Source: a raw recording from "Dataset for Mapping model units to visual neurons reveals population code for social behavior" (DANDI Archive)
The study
The authors ask how lobula columnar (LC) neurons, which carry visual signals from the fruit fly's optic lobe to its central brain, encode the sight of a female and guide the male's courtship. The dataset holds courtship sessions with LC types silenced, and calcium imaging of five types (LC6, LC11, LC12, LC15, LC17).

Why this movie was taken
It is one of many imaging sessions collected to measure LC responses to visual stimuli. A 4-7 day old male Drosophila, head-fixed on an air-supported ball, faced a screen on his right showing moving spots or an animated female. The tissue is one optic glomerulus (right hemisphere), the massed axon terminals of one LC type; the file does not say which. GCaMP6f brightens with calcium. Single-plane two-photon imaging. Left: fluorescence, fixed contrast. Right: smoothed rise above each pixel's 25th percentile in this clip, black to white. The clip is a short excerpt, 59.7 s in 200 frames (0.3 s apart), each averaging 15 raw frames. Sideways motion was corrected; movement in depth was not, and can change shape and brightness. Speckle is photon noise. Stimulus times and scale are not recorded; the picture may be rotated or mirrored.

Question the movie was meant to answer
Does calcium in this glomerulus change during visual stimulation, and if so when, where and by how much?

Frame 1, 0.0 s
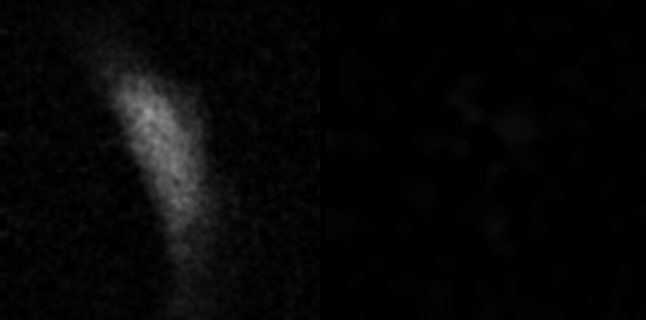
The axon terminals of one lobula columnar cell type are bundled here into an optic glomerulus, which appears as a compact, elongated neuropil, densest in its middle and fading at both ends. One of those faint ends may be the axon tract arriving from the lobula, or simply neuropil tilting out of the focal plane. Each LC neuron's dendrites sample a small patch of visual space in the lobula. When a feature its type prefers crosses that patch, the cell depolarises, voltage-gated calcium channels open in its terminals, and the calcium both drives transmitter release onto central-brain neurons and brightens GCaMP6f. In most LC glomeruli studied, terminals from neighbouring columns intermingle and retinotopy is largely lost, so a moving spot or animated female would probably raise calcium across much of the glomerulus rather than sweep along it. The indicator should rise within a few hundred milliseconds and decay over about a second.

At this moment the terminals are near their resting calcium level. The glomerulus is visible from baseline GCaMP6f fluorescence, with uneven brightness that probably reflects indicator and terminal density, while the rise map is almost empty, its faint patches no stronger inside the neuropil than noise would produce. Nothing yet indicates a visual response.

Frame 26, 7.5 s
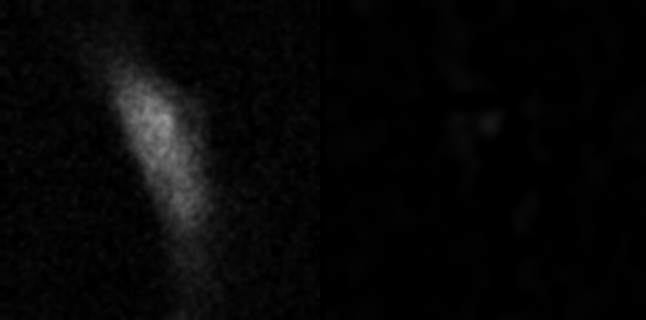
The terminals stay close to their resting calcium level through these 7.5 s, with no glomerulus-wide rise like the one expected if many LC cells were driven together. Either no preferred feature was on the screen, or whatever was shown drove the cells too weakly to see; without stimulus times these cannot be separated.

Faint rises flicker at different places along the neuropil without persisting or spreading. The strongest is a small patch now in the upper, denser part, where the fluorescence is also slightly brighter. It could be calcium entering a few neighbouring boutons, but it is new in this frame and barely exceeds the earlier flicker, so photon noise or a slight depth shift explains it as well. If it is calcium, the patch should brighten or fade over about a second.

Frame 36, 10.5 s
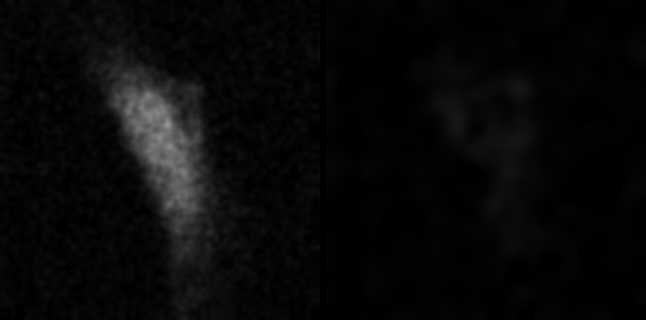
The terminals still show no strong, shared calcium rise, but the last frame brings the first faint change that follows the glomerulus rather than flickering at scattered points. The small patch seen at 7.5 s was already gone by 8.1 s and did not build up, so it was probably noise, or at most a very brief local event.

At 10.5 s a weak rise outlines the upper neuropil and runs down toward its lower part. It is clearest along the margins, including a dim strip of labelled neurites on one flank that now stands apart from the dense core. The core itself is hardly brighter. If many LC terminals were admitting calcium, the core should brighten too, so a small shift in depth bringing flanking neurites into the plane is the likelier cause. Weak drive to some terminals remains possible. A true response should grow and fill the core over the next few hundred milliseconds, whereas a shift would keep the altered outline or reverse it.

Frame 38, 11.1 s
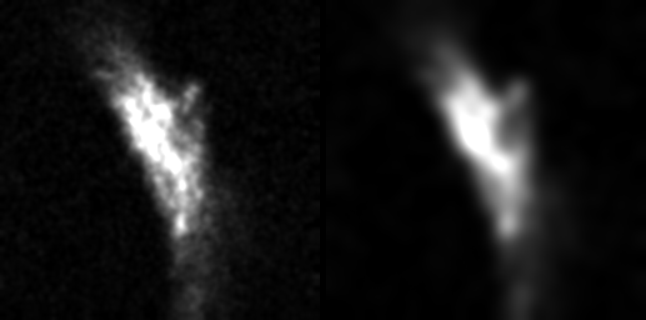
The LC population is now responding: within 0.3 s of the faint rise at 10.5 s, GCaMP6f in the core roughly doubles and calcium climbs along most of the glomerulus, and by 11.1 s it has climbed further and filled the dense core. This passes the test set earlier, so the 10.5 s change was probably the response's onset rather than mainly a depth shift. A shift could alter the outline but would hardly brighten the core this much in place.

The terminals start together along the length, with no sweep visible at this sampling, as expected if intermingled axons share strong visual drive. A band in the lower part climbs more slowly, up by about 70% at 10.8 s when the upper core has doubled, yet the tip beyond it is not late. Bright grains emerge at 10.8 s, probably boutons or neurite segments with more calcium than their neighbours. The core keeps gaining while the flanking strip has already lost about a sixth of its rise, mostly at its tip, so terminals differ in drive or timing, or the tissue has moved slightly. The core's larger absolute rise reflects its denser indicator: relative to rest, the sparse strip gains at least as much, although display saturation hides the core's peak. A preferred stimulus is the likely trigger, though its timing is unknown.

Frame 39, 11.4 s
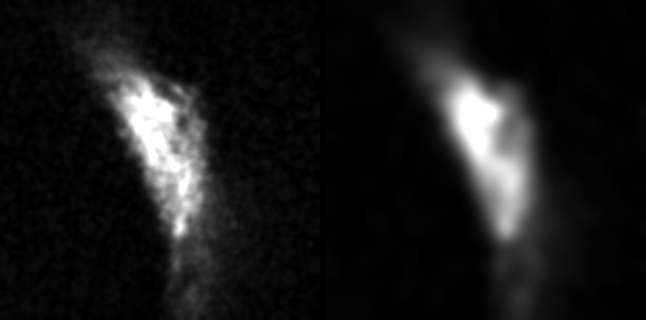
The LC terminals hold their high calcium for another 0.3 s, so drive to the population is probably continuing, although GCaMP6f's slow decay alone could keep the signal up this briefly. The response is no longer climbing everywhere. The upper core brightens and its strongest zone widens toward the flank, the lower glomerulus fills in more evenly, and the brightest spot at the core's lower end dims.

This could mean that different terminals dominate as the stimulus crosses the visual field, but tissue movement probably explains much of it. The flanking strip, a separate spur at 11.1 s, is now joined to the core by thin neurites across the former gap, and calcium cannot rearrange neurites. A depth shift, perhaps from the fly moving, would bring a slightly different set of terminals into the plane. The shared rise still reads as a response; its fine pattern should not be taken as a map of visual space.

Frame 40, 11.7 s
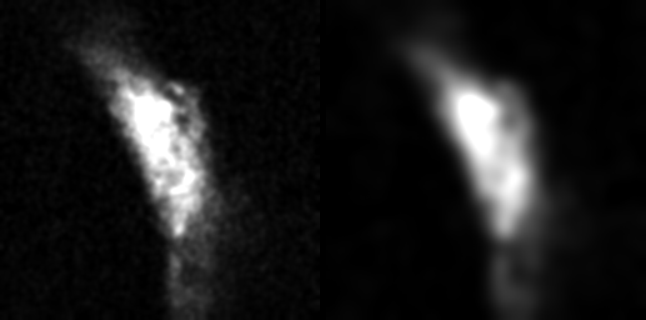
The LC terminals are still strongly active, and calcium is probably still entering some of them. The lower glomerulus brightens on the side of the flanking strip and now forms a second peak below the upper core. Decay of GCaMP6f alone could hold the signal up but would not add to it, so the possibility raised at 11.4 s that slow decay explains the plateau is weaker, unless the tissue moved again.

The upper core stays at the display limit, so any further rise or early fall there is hidden. The strip adds about a fifth to its rise, much like the lower neuropil beside it, and the lower part of the gap between strip and core fills in. Beyond the lower end, faint neurites also brighten, outlining a dimmer centre. These could be weakly driven terminals or axons of the same cells, but the grain has rearranged again, so a depth shift probably contributes. The second peak therefore cannot be taken as activity travelling down the glomerulus.

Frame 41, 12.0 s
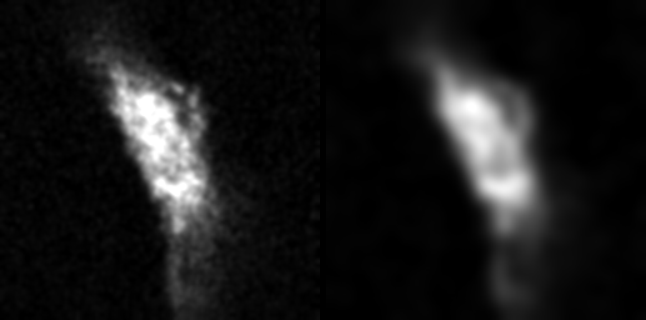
The LC terminals have probably passed their peak. Calcium falls over much of the glomerulus in this 0.3 s: the upper core drops below the display limit in the rise map except for a small spot, the lower tip loses about a third of its rise, and the faint neurites beyond both ends dim too. Because dense core and sparse ends decline together, the likeliest reading is that visual drive has weakened, so influx no longer keeps pace with the buffering and pumping that clear calcium from the boutons. The terminals remain well above rest, as expected with GCaMP6f's slow decay.

The decline is not shared everywhere. The flanking strip as a whole holds its level, its tip brightening while its middle fades. The second peak seen at 11.7 s is replaced by a band across the lower glomerulus, which brightens on the side away from the strip, while a dimmer pocket opens above it. Some terminals may still be driven in the strip and band, but the grain has rearranged again, so a depth shift could explain both and part of the dimming. Continued fading over the next second would support the end of the response.

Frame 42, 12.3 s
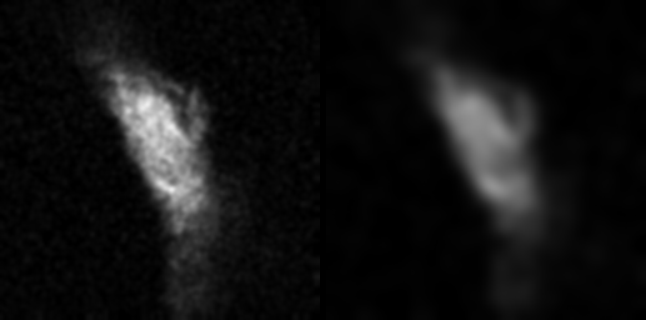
The LC terminals are now clearing calcium quickly, so the fading predicted at 12.0 s is under way and the visual drive has probably dropped sharply or ended. In 0.3 s the rise above baseline falls by very roughly two-fifths in the upper core, and the lower band falls about as much. Loss this fast is plausible for GCaMP6f releasing calcium as buffers and pumps clear the boutons, with little new influx. Because the core, flanking strip and lower neuropil all dim together, most terminals probably lost their drive at about the same time.

The lower band is no longer gaining, which weakens the idea that its terminals were still being driven. It fades more on the strip side, leaving a small peak on the other. The gap between strip and core has also reopened toward its 11.1 s form, so a depth shift may add to the dimming, but it is unlikely to explain so general a fall. The terminals remain above rest.

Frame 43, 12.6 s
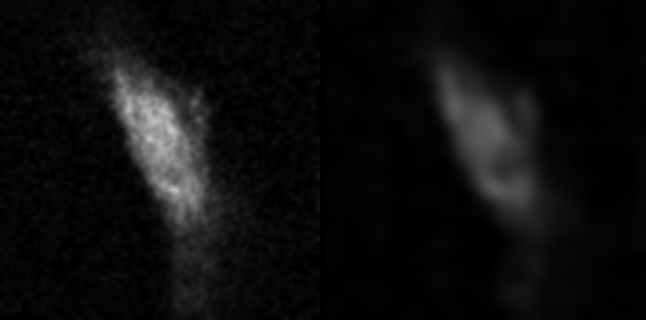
The LC terminals continue to clear calcium, with little sign of renewed drive. The upper core again loses roughly two-fifths of its rise above baseline in 0.3 s, about the same fraction as in the previous interval. A constant fractional loss is what passive clearance would give: buffers and pumps lower calcium in the boutons, and GCaMP6f releases it with a half-time near 0.4 s. This supports the reading that influx had largely stopped by about 12.3 s, although two intervals are too few to establish an exponential.

The lower band and the flanking strip fade too, so the shared ending holds across the glomerulus. The fall is smaller along the upper margin opposite the strip, which now stands out as a streak, while the pocket above the lower band is more distinct. Some terminals may clear more slowly or have kept weak drive, but the grain and upper outline have also changed, so a depth shift is at least as likely. Calcium remains above rest.

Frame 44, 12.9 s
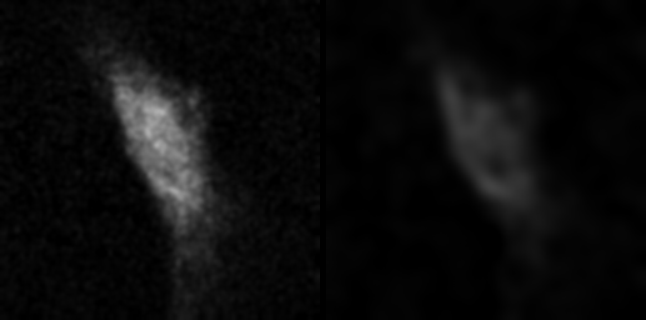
The LC terminals are still clearing calcium, with no sign of new visual drive. The upper core loses close to two-fifths of its remaining rise for a third successive interval, equivalent to a half-time of about 0.4 s. That steadiness strengthens the case for near-exponential decay, in which boutons buffer and pump out calcium while GCaMP6f unbinds it. Little influx need be continuing.

The flanking strip fades at about the same pace and keeps somewhat over a quarter of its peak rise, so its sparse terminals are clearing like those of the core. The margin opposite it and the lower band fade a little less. The core, brightest during the response, is now no brighter than this rim, while the pocket above the lower band persists. Terminals along the rim could clear calcium more slowly or keep some weak drive. However, a residue that follows the neuropil's edge is also what slightly displaced tissue would leave, so a depth shift remains at least as likely. Calcium is still modestly above rest over most of the glomerulus.

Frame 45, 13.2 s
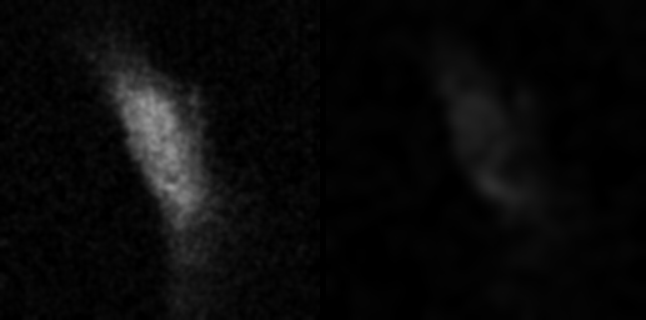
The LC terminals are almost back at resting calcium, about 1.2 s after the decline began. The upper core loses another two-fifths to a half of its remaining rise, close to the earlier intervals, so clearance by buffers and pumps with GCaMP6f unbinding still explains the fall without new visual drive.

The streak along the upper margin, which at 12.9 s might have marked slow-clearing or still-driven terminals, now fades faster than the core and nearly disappears. Slow clearance would not end so abruptly, so that streak was probably mostly displaced tissue, although weak drive that has just stopped is not excluded. The lower band fades less and is now the strongest residue, while the former pocket opens into a wider dim area toward the strip side. Some terminals in the band may retain calcium longer, but the band also follows the neuropil's edge, so a small depth shift could equally produce it.

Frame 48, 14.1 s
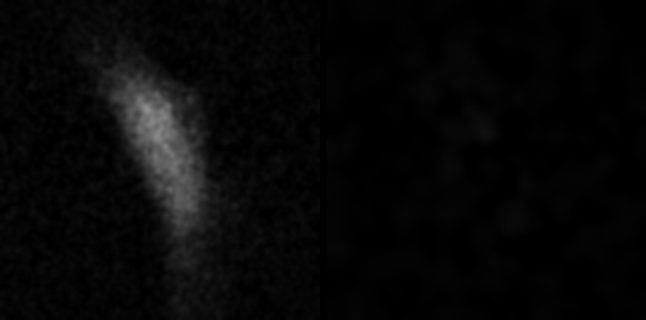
The LC terminals have returned to resting calcium, so the response that began near 10.5 s is over. The core's remaining rise fades further by 13.5 s, is patchy at 13.8 s, and by 14.1 s only specks near the noise level remain, while the glomerulus still shows its resting GCaMP6f fluorescence. With no sign of renewed drive, the boutons have probably finished buffering and pumping out the calcium, and transmitter release should have fallen back too.

The lower band, the strongest residue at 13.2 s, roughly halves within 0.3 s and drops to about the core's level. The core halves over the same step, so within the noise the two are clearing alike. This does not tell slower clearance in the band from slightly displaced tissue. A faint mid-glomerular patch at 13.8 s does not persist, so it is not a second response.

The whole transient lasted about 3.5 s, with strong drive probably confined to the first 1.5 s. Any dip below rest would be largely hidden, because the map shows only rises.

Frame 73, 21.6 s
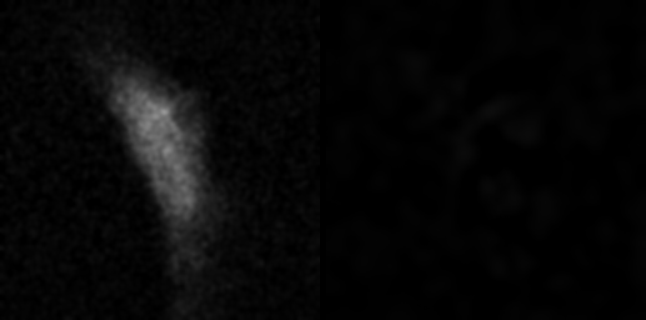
The LC terminals stay near resting calcium for most of these 7.5 s, with nothing approaching the earlier response. Drive to the population has therefore probably stayed weak or absent, either because no preferred feature was shown or because the cells had adapted; without stimulus times these cannot be separated.

Two small rises do follow the glomerulus. At 14.4 s, just after the return to rest, the core brightens by about 10%, from its upper part down to the lower band, and is back at rest by 15.0 s. At 19.2-19.5 s it gains about 9%, first along much of its length with a few brighter grains, then mainly in the upper and middle core, and this is gone by 20.4 s. A brief, weak drive to a subset of terminals would look like this, since GCaMP6f decays this fast, but a small depth shift is not excluded. The blank rise map from about 17.4 to 18.6 s is not a calcium dip, because the background outside the neuropil darkens too, pointing to a field-wide signal offset.

At 21.6 s only a thin arc crosses the upper neuropil while most of the core stays at rest, which could be slightly displaced tissue or noise rather than a new response.

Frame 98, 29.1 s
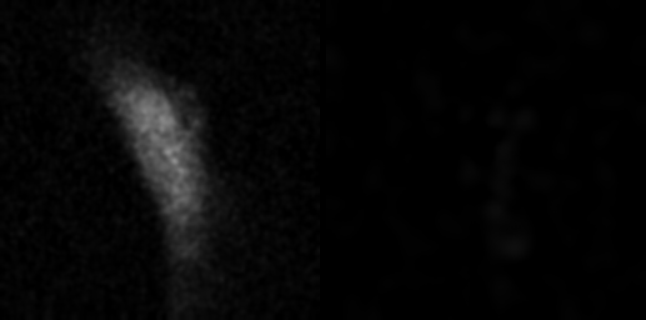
The LC terminals again spend most of this interval near resting calcium, but at 24.0 s they probably show a small shared rise, about 15% in the core. It builds from a fainter rise at 23.7 s, fills the upper core, runs down to the lower end and reaches the flanking strip, so it covers dense and sparse parts much as the 11 s response did, though roughly ten times more weakly. It is absent at 22.8 s and mostly gone by 25.2 s, when a faint remnant lies on the strip side. A brief, weak drive to many LC cells, or strong drive to a few whose axons spread through the glomerulus, would produce this. A depth shift is less likely to brighten so much of the core while leaving the outline in its resting form, but cannot be excluded.

The arc seen at 21.6 s is followed within 0.3 s by a weaker rise, about 8%, along the length of the core, lingering at 22.2 s and fading at 22.5 s. It may be a still weaker shared drive, too small to tell from tissue movement. At 29.1 s only a thin line along the strip side and a patch at the lower end remain, more like slightly displaced tissue than renewed drive.

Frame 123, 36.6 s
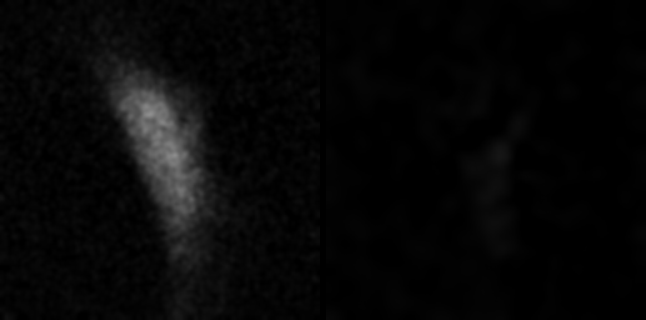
The LC terminals stay close to resting calcium for another 7.5 s, with no shared rise like the one near 11 s, or even the weak one at 24.0 s. Drive to the population was therefore probably weak or absent at the sampled moments. A transient shorter than about a second could have been missed between them.

The faint rises that do appear keep changing place: a line along the strip side at 30.3 s, a mid-glomerular patch at 31.5 s, a small upper patch at 33.0 s. Active boutons could flicker locally, but at 33.0 s the neuropil itself changes form, its upper core compact and bright while the lower part dims and blurs, and it regains its shape by 34.2 s. Calcium entry would not do this, so a brief depth shift is likelier, and the lower dimming need not mean calcium fell below rest.

At 36.6 s a weak rise covers the lower half and reaches toward the strip, sparing the upper core. Weak drive to some terminals is possible, but displaced tissue explains it equally well.

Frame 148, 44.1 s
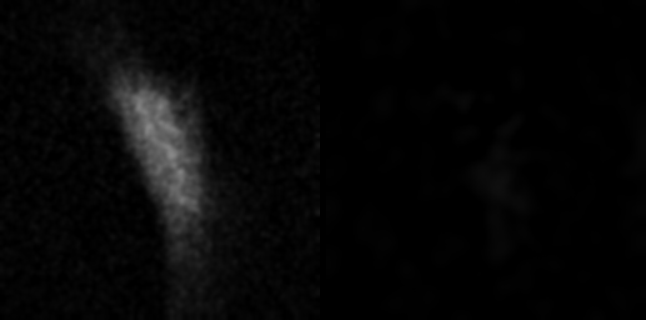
The LC terminals stay near resting calcium for most of another 7.5 s, but they probably show one small shared rise, centred on 42.3 s. The core gains about 14%, close to the rise at 24.0 s and about a tenth of the response near 11 s. It starts in the middle and lower core at 42.0 s, spreads through the upper core and toward the lower end at 42.3 s, and has mostly gone by 42.9 s. Brief, weak drive to many LC cells, or strong drive to a few, would produce this, with buffers and pumps clearing the boutons in well under a second. The flanking strip hardly joins in, unlike at 24.0 s, and the grain had shifted at 41.7 s, so tissue movement may contribute.

The weak lower-half rise at 36.6 s strengthens slightly by 37.8 s, mainly in the middle and toward the strip, touches the upper core at 38.1 s and has largely gone by 39.0 s. Other faint rises return along the strip side and lower middle at 41.7 s, before the shared rise, and a trace remains at 44.1 s. These spare most of the upper core. Small depth shifts could explain them, although local activity in a few boutons remains possible.

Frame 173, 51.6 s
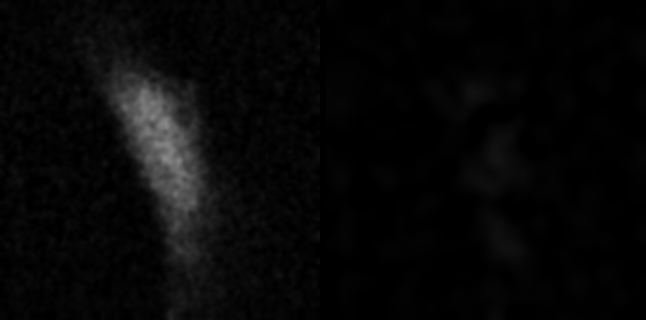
The LC terminals remain near resting calcium, apart from two possible weak rises of about 8%. The first, at 45.3 s, includes the upper core as well as the middle, with patches on both flanks, though little reaches the lower end. Brief, weak drive to some LC cells could produce this, as at 24.0 s, and it is gone within 0.3 s to 0.6 s. However, the core also looks broader and its grain has changed, so a depth shift remains a serious alternative. The nearly blank map at 46.5 s exaggerates the fall, because the background darkens too, but the mid-glomerular rise is still absent at 48.0 s.

The second, at 49.8-50.1 s, lies in the middle and lower core, which gain about 13% while the upper core gains only a few per cent. A remnant stays in the middle at 50.4 s, and separate upper, middle and lower patches follow at 51.6 s. The partial spread suits either weak drive to some terminals or a small tissue shift, and neither rise builds into a strong shared response.

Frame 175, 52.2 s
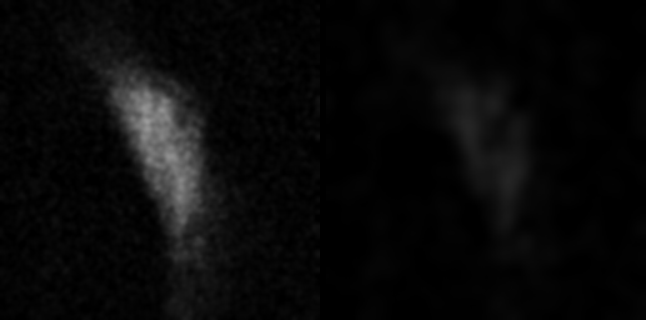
The LC terminals may be starting a second shared response. Within 0.3 s, a weak rise appears along both sides of the upper core, joins in the middle and runs down the tapering lower glomerulus, with a faint trace toward the upper end. It includes dense neuropil, unlike most recent flickers, and is much weaker than the 11 s response. The separate patches at 51.6 s had largely faded by 51.9 s, so they were not its beginning.

If this is calcium, many LC cells are probably just being recruited, and GCaMP6f lags the influx. The first response also began as a faint outline, at 10.5 s. However, a dim pocket remains between the two arms, and the glomerulus now narrows to a sharper lower point with its strip side fuller. Calcium would not reshape it this way, so a depth shift probably contributes. Growth that fills the pocket over the next few hundred milliseconds would favour a response.

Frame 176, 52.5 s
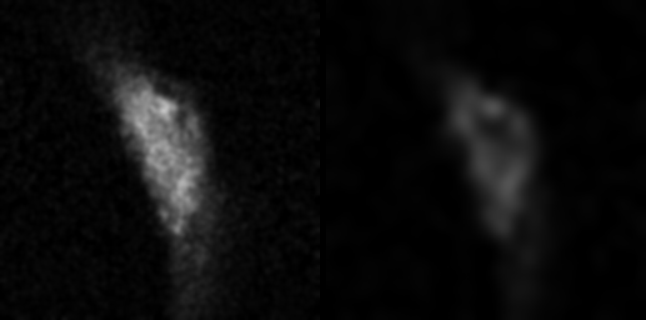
The LC population is probably entering a second shared response. The weak rise at 52.2 s roughly doubles in 0.3 s along most of the glomerulus, so calcium is likely entering many terminals at once, as visual drive to many LC cells would produce. The fluorescence also becomes grainier, with bright specks that may be the more active boutons, as at 10.8 s. Faint neurites beyond the lower end brighten too.

The test set at 52.2 s is only partly met: the lower part of the pocket fills, but a smaller dim area remains in the upper core, beneath a new bright spot on its margin. Those terminals may be weakly driven or lagging. However, the lower end is blunter and the outline has shifted again, so displaced tissue probably shapes this pattern. A depth shift alone explains such broad growth less well. The rise is still far below the 11 s peak; further filling of the upper core would settle it.

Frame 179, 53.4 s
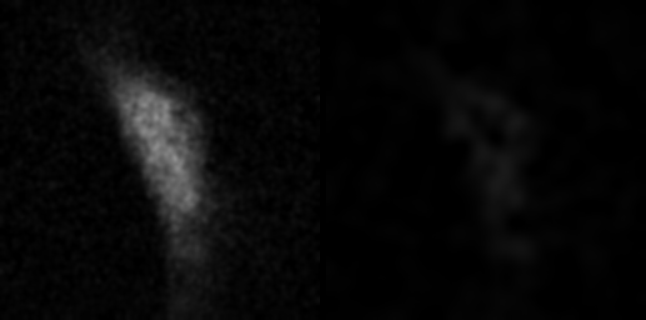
The LC terminals probably had only a brief, weak shared response, already nearly over. Calcium gains slightly more in the lower middle of the glomerulus by 52.8 s, where the two arms join, then falls along the whole length, leaving faint traces by 53.4 s. A short visual drive to many LC cells that stopped around 52.8 s would explain this, with pumps and buffers clearing the boutons as GCaMP6f unbinds calcium.

The test set at 52.5 s fails, however: the pocket in the upper core never fills and stays dim throughout the fall, unlike the core near 11 s. The last 0.3 s also removes well over half of the remaining rise, faster than the steady two-fifths seen after the first response, while the neuropil loses its coarse grain and its sharp lower point. Tissue returning to its earlier depth therefore probably adds to the loss, so the size of any calcium transient is uncertain.

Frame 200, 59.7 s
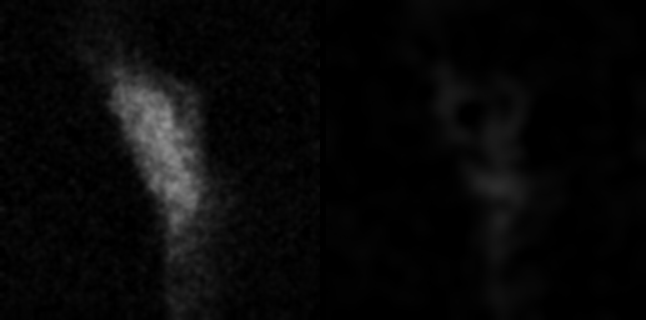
The LC terminals probably show two more weak, shared rises before the clip ends. Calcium climbs again at 54.0-54.3 s, to about 17% above rest in the core, with a bright grain near the lower end, before the previous rise has fully cleared. It falls by 54.6 s, and the terminals are at rest from 55.5 s to about 57.9 s. At 58.5 s the core then jumps by nearly a quarter. A streak runs along it and faintly into the neurites beyond the lower end, and a bright grain reappears in about the same place, perhaps the same boutons being driven again. The streak fades slowly through 59.1 s, more slowly than the clearance after the 11 s response, so weak drive to some LC cells may have continued.

By 59.7 s the streak is gone, leaving a ring around a dim pocket in the upper core and a band near the lower end. This new band and the changed outline suggest displaced tissue, so a depth shift may account for part of these patterns.

Across the clip, only the response from about 10.5 to 14 s is clear: strong and shared along the glomerulus. The rise near 52.5 s is next, at about two-fifths above rest, then the one at 58.5 s. Those near 24, 42 and 54 s are smaller still, and without stimulus times none can be tied to a particular visual feature.

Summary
The axon terminals of one LC cell type form this optic glomerulus. When a preferred visual feature depolarises the cells, calcium enters the terminals, drives transmitter release and brightens GCaMP6f. The terminals sat near resting calcium until 10.5 s, when a faint rise appeared. By 10.8 s core fluorescence had doubled, and by 11.1 s calcium had climbed along most of the glomerulus and filled the dense core, as strong drive to many LC cells would produce. It stayed high through 11.7 s and fell from 12.0 s. The upper core then lost about two-fifths of its remaining rise every 0.3 s, consistent with buffers and pumps clearing calcium, and GCaMP6f unbinding it, with little new influx. Rest was regained by about 14.1 s. For the remaining 45 s the terminals stayed near rest, apart from brief, weaker rises: about 40% at 52.8 s, 23% at 58.5 s, and about 15% near 24.0, 42.3 and 54.3 s. These may be weak shared drive, but the tissue's outline or grain changed during several of them, so depth shifts may contribute.

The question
Partly. Calcium clearly changes once, from about 10.5 to 14 s, rising along the whole glomerulus. The absolute rise is largest in the upper core (11.1–11.7 s), where the indicator is densest. Relative to rest, the flanking strip, the lower tip and the neurites beyond both ends gain at least as much, roughly two- to threefold above rest. The frames at 0.0, 11.7 and 13.2 s show rest, response and near-recovery. Core fluorescence reaches at least 2.5 times its resting level, but display saturation hides the peak, so the size is only a lower bound. The weaker rises are uncertain, and the last pattern, at 59.7 s, looks partly like displaced tissue. Because stimulus times are missing, the movie cannot show that vision caused the response, or which feature did.

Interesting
1. Strong activity is rare: one large response in a minute, with every other rise at most about a quarter its size. The cells may be selective, may adapt, or may be gated by the male's behavioural state. I am confident of the rarity here, but not of its cause. Repeating identical stimuli with known times while tracking walking would separate these.

2. The terminals begin to rise within the same 0.3 s or so, with no ordered sweep along the glomerulus. This fits intermingled axons with little retinotopy, which multicolour labelling found in most LC glomeruli (PMC5293491), or a stimulus driving many columns at once. The timing is not identical everywhere: a band in the lower part climbs more slowly and holds its peak until 12.0 s, while the tip beyond it has already begun to fall. I am only moderately confident, since sampling, saturation and tissue movement could create or hide order. Small spots at different positions, imaged faster in volume, with single axons labelled, would test it.

3. The grain and outline change during the strong response and around some weak rises. The fly may move when these LC cells are active, perhaps because they guide behaviour, or movement alone may create the weak rises. Confidence is low. Co-expressing a calcium-insensitive red protein and recording ball motion would separate calcium from displacement and show which comes first.

